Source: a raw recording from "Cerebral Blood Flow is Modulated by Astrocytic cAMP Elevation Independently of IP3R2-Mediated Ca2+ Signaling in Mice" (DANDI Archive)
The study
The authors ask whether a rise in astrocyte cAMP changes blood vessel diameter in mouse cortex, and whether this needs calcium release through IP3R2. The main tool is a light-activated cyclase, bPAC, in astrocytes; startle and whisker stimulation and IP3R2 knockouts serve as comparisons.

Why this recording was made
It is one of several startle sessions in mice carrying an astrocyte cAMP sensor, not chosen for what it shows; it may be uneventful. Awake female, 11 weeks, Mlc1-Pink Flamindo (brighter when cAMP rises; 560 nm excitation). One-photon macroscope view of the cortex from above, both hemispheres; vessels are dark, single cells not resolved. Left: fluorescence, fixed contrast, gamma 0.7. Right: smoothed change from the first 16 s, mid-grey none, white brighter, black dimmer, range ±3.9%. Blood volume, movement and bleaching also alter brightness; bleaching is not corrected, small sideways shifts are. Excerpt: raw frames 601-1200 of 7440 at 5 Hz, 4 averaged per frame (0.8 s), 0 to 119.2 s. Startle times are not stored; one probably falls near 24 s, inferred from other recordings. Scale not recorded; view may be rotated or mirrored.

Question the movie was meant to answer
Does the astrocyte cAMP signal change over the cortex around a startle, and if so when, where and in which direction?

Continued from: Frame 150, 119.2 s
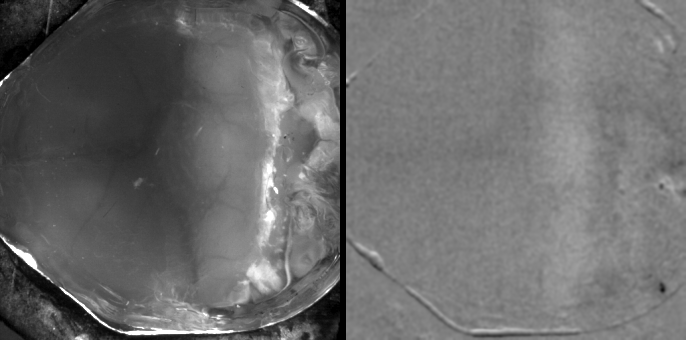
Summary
Cortical astrocytes lie between noradrenaline-releasing axons and blood vessels, so arousal can raise their cAMP while movement and blood flow change how much sensor light escapes. Here blood or mechanics appear to dominate. At 4.0 and 16.8-17.6 s, movements accompanied brief brightening of the presumed sinus junction. Near the inferred startle, the sinuses brightened from 23.2 s and peaked at 24.8 s, about 6% at the junction; cortex (about 2%) and posterior tissue, probably cerebellum (about 4%), peaked at 26.4 s, and more than half of most of this was lost by 27.2 s. Muscle contraction probably drove blood from the veins, which then refilled. At 28.0-29.6 s the brain dimmed below baseline with fine vessels standing out dark, leaving the sinuses brighter than their surroundings. A slower venous brightening then built to about 37 s and faded over about 50 s. Another movement repeated the fast phase at 78.4-80.0 s, with a tail to about 93 s. Posterior tissue brightened from about 34 s, held at 1.7-1.9% through 48-78 s, and fell to 0.7% by the end.

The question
The movie answers this only partly. Four other sensor mice show a similar flash along the sinuses at 23.2-24.0 s, which supports the inferred startle time. Cortex changed in three steps: up within 3 s, down to 0.6-1% below baseline at 28.8 s, then weakly up, 0.3-0.4% in both hemispheres from about 37 to 68 s, returning to baseline by about 92 s. The first two are too fast and too closely tied to vessels to assign to cAMP. The third has a slower course, but is strongest beside the sinuses and declines with them, and it varies among the other mice. Blood alone can cause brightness changes of about 1% in a cAMP-insensitive fluorophore [PMC12119086]. In other work a startling air puff raised astrocyte calcium without detectable cAMP [PMC6981284]. I therefore see no cortical change that can be assigned to cAMP, although a small delayed rise is not excluded. The posterior band is the larger slow candidate, equally ambiguous.

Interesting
1. The sinuses brightened fast with movement, then slowly with little rim shift (28.8-37 s). This could mean squeezing followed by a change in drainage or venous oxygenation; early loss of blood from large veins before cortical vessels fill is also seen when mice start to walk [PMC11931294]. I am fairly sure of two phases, unsure of the causes. Reflectance imaging at two wavelengths, with muscle recording, would separate blood volume from oxygenation.

2. The posterior brightening outlasted the first venous wave, recurred in all four other mice, and here declined by more than half from 80 s while the rim offset hardly changed, so brain position is a poor sole explanation. It could be sustained cAMP in cerebellar astrocytes, including Bergmann glia, or lower blood volume; confidence in cAMP is low. Mice carrying a cAMP-insensitive fluorophore, beta-blockers, and two-photon imaging with focus tracking would test it.

3. One sinus branch repeatedly brightened more than the other (24.8, 35.2, 79.2 s), and even the small posterior-margin shifts at 94.4 and 115.2 s lifted the junction by 0.6-0.9%. Unequal drainage or posture may explain the asymmetry. I am confident of it in this animal, but uneven focus or window pressure could contribute. Venous angiography, repeated across mice with posture video, would test it.

